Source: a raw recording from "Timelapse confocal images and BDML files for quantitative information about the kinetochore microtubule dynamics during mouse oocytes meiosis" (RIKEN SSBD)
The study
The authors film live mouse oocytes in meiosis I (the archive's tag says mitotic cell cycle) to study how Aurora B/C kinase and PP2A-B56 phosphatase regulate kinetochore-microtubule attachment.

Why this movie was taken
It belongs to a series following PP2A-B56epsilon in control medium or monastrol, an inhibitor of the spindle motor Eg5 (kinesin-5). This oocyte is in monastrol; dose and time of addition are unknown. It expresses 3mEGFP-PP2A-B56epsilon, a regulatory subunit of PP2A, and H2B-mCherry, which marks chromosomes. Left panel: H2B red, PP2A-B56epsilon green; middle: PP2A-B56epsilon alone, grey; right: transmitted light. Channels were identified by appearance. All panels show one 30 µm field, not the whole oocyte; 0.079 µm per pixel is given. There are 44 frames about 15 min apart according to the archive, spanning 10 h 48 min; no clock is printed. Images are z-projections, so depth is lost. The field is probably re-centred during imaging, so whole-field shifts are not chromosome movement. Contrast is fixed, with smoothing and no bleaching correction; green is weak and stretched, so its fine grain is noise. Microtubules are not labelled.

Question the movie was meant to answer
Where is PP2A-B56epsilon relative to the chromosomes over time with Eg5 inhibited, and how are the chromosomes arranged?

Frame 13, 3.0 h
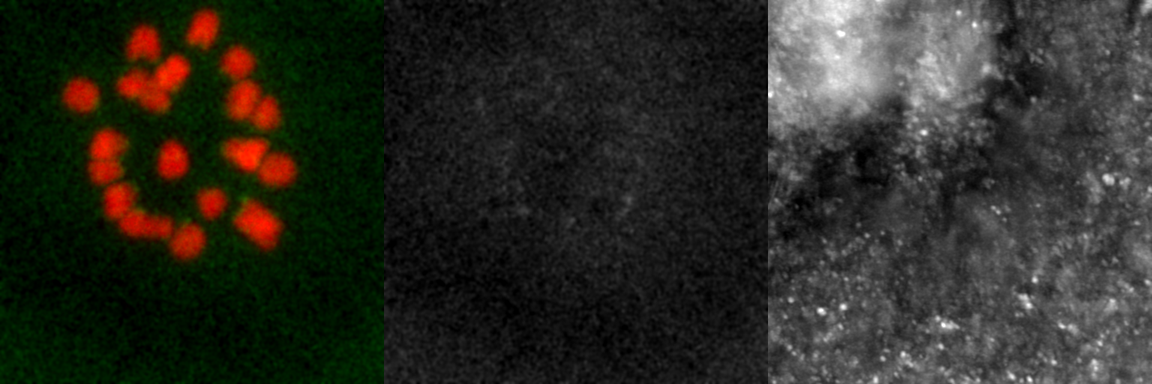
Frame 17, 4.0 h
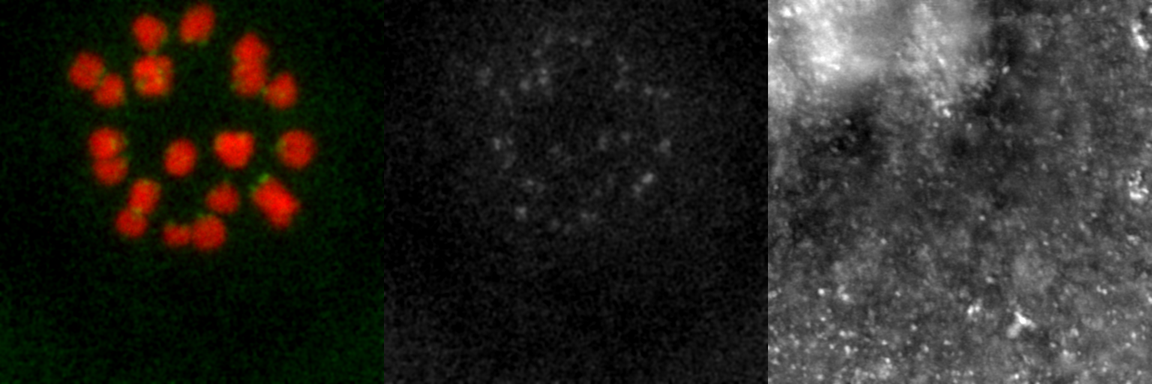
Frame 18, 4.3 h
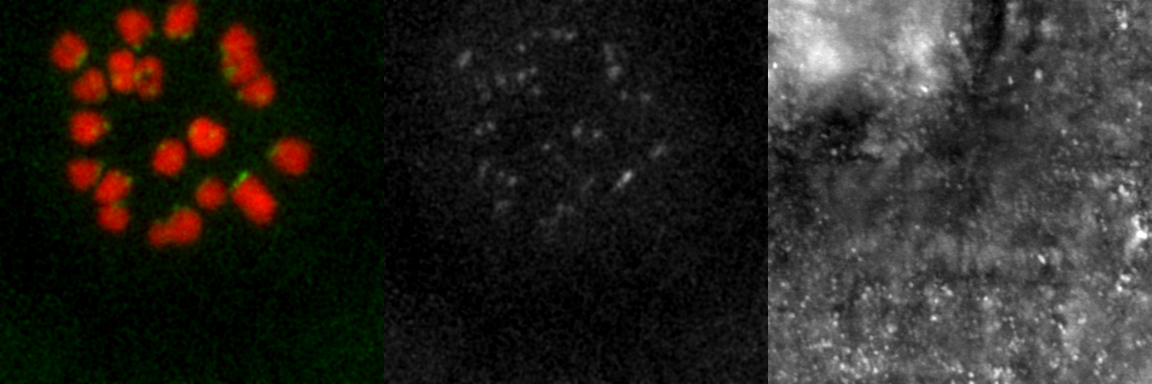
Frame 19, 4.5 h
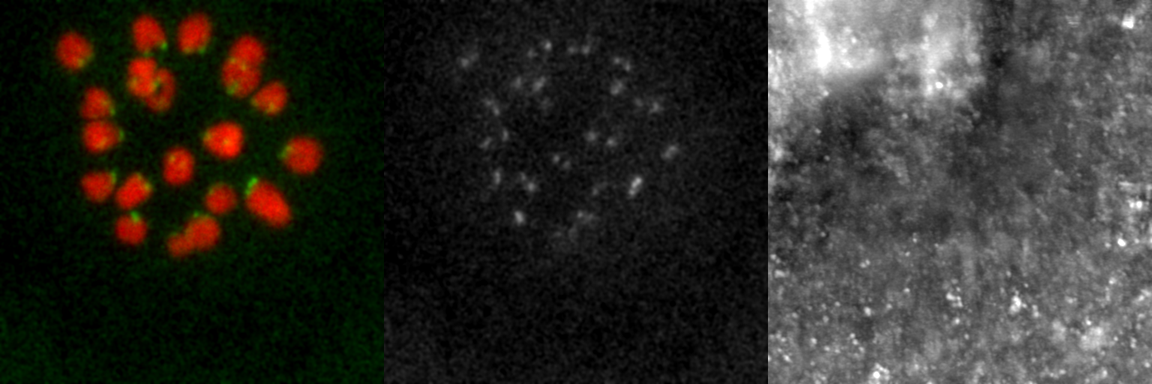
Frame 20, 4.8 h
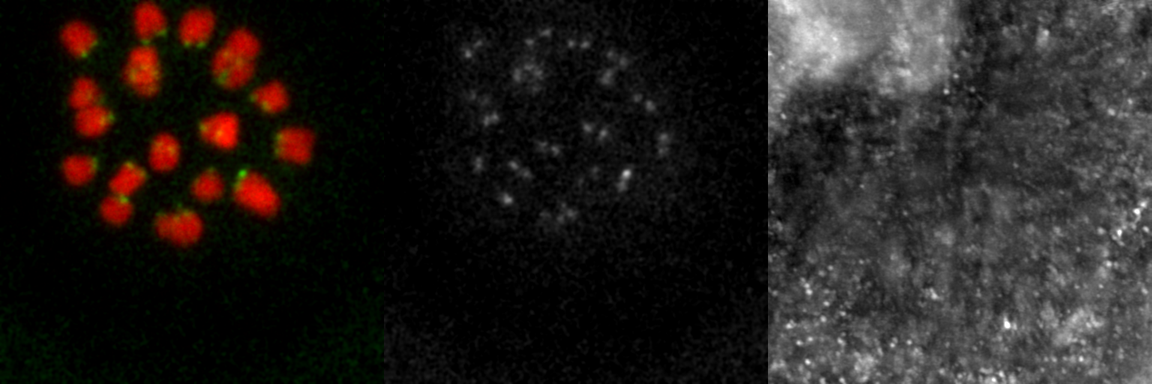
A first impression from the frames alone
PP2A-B56epsilon loads late and gradually near kinetochores, after the radial ring is built and without bi-orientation. Seen: the hollow ring is in place by about 2.3 h, when B56epsilon shows no foci. Hints appear at 2.8-3.0 h, clear foci at 4.0 h, and brightening continues to about 7 h while the haze falls. No plate forms, and foci persist to 10.8 h. Known: in other mouse oocytes PP2A-B56 rises with time, independently of tension, proposed to follow Cdk1/Plk1 activity [PMC7072534]. Inference: the radial arrangement comes before visible B56epsilon by 1 h or more, so it may not need this pool. B56epsilon could consolidate an existing geometry rather than create it. An undetected early pool remains possible because the early haze is high.

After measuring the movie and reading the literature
Phosphatase loads late, even without a chromosome plate
In one mouse egg whose spindle motor was blocked, a phosphatase subunit built up slowly on the inward side of the chromosomes over hours, starting at about the same time as in one untreated egg whose chromosomes stretched and lined up, which fits what reviews say the original study reported.

What could not be tested comes first. Nothing here blocks B56 recruitment, labels microtubules or marks kinetochores, and there is one oocyte per condition. So whether the ring needs B56, and what drives loading, are untested.

Seen: after envelope breakdown (0.5 h), the chromosomes of one monastrol-treated oocyte spread into a ring by 1.8-2.3 h and never form a plate. PP2A-B56epsilon is then a haze. Foci exceed all rotated masks from frame 14 (3.3 h; frames 12-13 do not). They reach half maximum 4.8 h and 90% 7.8 h after breakdown. The strongest green lies on the inward side in 16/17 outer segments at frame 13 and 15/16 to 20-segment totals of 19/20 at frames 20 and 28. The first reader's description holds, with 'nearly all' for 'all'.

Could processing make it? Synthetic foci under a fifth of late brightness would have been detected in every early frame tested, so falling haze alone does not explain the rise. Bleaching would act oppositely. Projection loses depth and can hide outward foci or make a shell look like a ring; contrast stretching and black clipping prevent absolute amounts; averaging could turn diffuse haze into apparent enrichment.

That last risk matters for the early signal. Aligned bivalents show inward green in 30/35 measurements at frames 10-11 and 13/16 at frame 9, with null rotated and tangential controls, at about 6-9% of late values. But frame 8 is null (7/16), and a focal test at frame 10 is 11/19. A small early pool is likely, not proved to be at kinetochores. It means the gap of an hour or more applies to visible foci only.

The control repeats late loading (1 of 1). Onset is 2.5-2.8 h after breakdown in monastrol and 2.5-3.0 h in control under every threshold tried, and half of the 5-6 h level comes at 4.0 h in both, although control bivalents stretch and align by eye. Against this, monastrol is slower relative to its own maximum (half-rise 4.8 against 4.0-4.3 h). Crowding, arrest and scaling confound that, but partial dependence on attachment is not excluded. The control signal collapses at anaphase I; monastrol's persists without division.

Nearest opened paper: PMC7072534, a review attributing timed, tension-independent PP2A-B56 accumulation to Yoshida and colleagues 2015, the probable source, which I could not open. The record has no text. Monastrol geometry is also expected. Left as new is only ring-before-visible-foci in one oocyte, without evidence that the order matters. Interest is low.

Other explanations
1. Unmasking by falling haze: foci existed all along. Against: injected 30-grey foci (18-20% of late peaks) are detected in every early frame tested, and aligned signal rises about 17-fold from frames 10-11 to 40 (3.1 to 51.5). A pool below about 10% is not excluded. 5-10% as main cause.
2. Rising tagged-protein level. Against: displayed haze falls from 81 to 0, but black clipping and possible bleaching hide the true total. 5-10%.
3. Compaction and merging of paired foci. Contributes late; not sole cause, as the summed signal in a fixed-width chromosome mask also rises from 83 to 869 (frames 10 to 36).
4. Sgo2 centromeric pool instead of, or with, BubR1 kinetochore pool. Cannot be separated without a marker; a mixture is likely.
5. Loading partly responds to attachment, giving slower filling in monastrol. Not excluded with one oocyte each; about 15%.
6. Ring depends on weak early, or unlabelled, B56. Not tested. Equally the ring may be simple monopolar spindle geometry. The control also looks loosely hollow around 2 h before its foci, though its centre filling is only 0.60-1.13 then.

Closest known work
Nearest opened: PMC7072534 (review). Same: PP2A-B56 rises with time and independently of tension in mouse oocytes. It cautions that Cdk1/Plk1 setting the timer is unproven. Left as new: only the order of monastrol ring versus visible B56 foci, in one oocyte, and that may be in the unread source.
PMC7363986 (opened passages): summarises the same source; attachments stabilise 4-6 h after breakdown through CDK1-BubR1-PP2A, fitting the half-rise here.
PMC7253481 (opened passages): same laboratory as the probable source; 100 uM monastrol blocks spindle bipolarisation; Prc1 at kinetochores is unaffected. It cites Mailhes 2004, whose title reports syntelic orientation after monastrol, consistent with inward-facing foci. No B56 in the passages read.
PMC12357305 (opened passages): B56 at centromere through Sgo2 and kinetochore through BubR1 in mouse prometaphase I.
PMC5612927 (opened passage): Sgo2 recruits PP2A-B56.
PMC4319955 (opened passages): PLK1 phosphorylates BubR1 and supports stable attachment; no B56 imaging in the passages read.
PMC7787666 (abstract only): C. elegans BUB-1/PP2A-B56.

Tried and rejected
Peak counts above a fixed threshold failed because noise changes with haze. Rotated masks overlap real foci late, so they serve only for onset. Control chromosome length was mostly unmeasurable after frame 8 because bivalents merge in projection, so control stretching is by eye. The brightest control spot was excluded by dropping the top peaks. Early inward signal: 4 boxes, tangential and focal tests were tried; the inner box (4-12 px) is null at frames 8-9 and the focal test is weak at frame 10, so the earlier wording 'a real early pool' is withdrawn. The earlier wording 'the control is decisive' is withdrawn because n is one per condition. PMC3220673 gave no monastrol match.

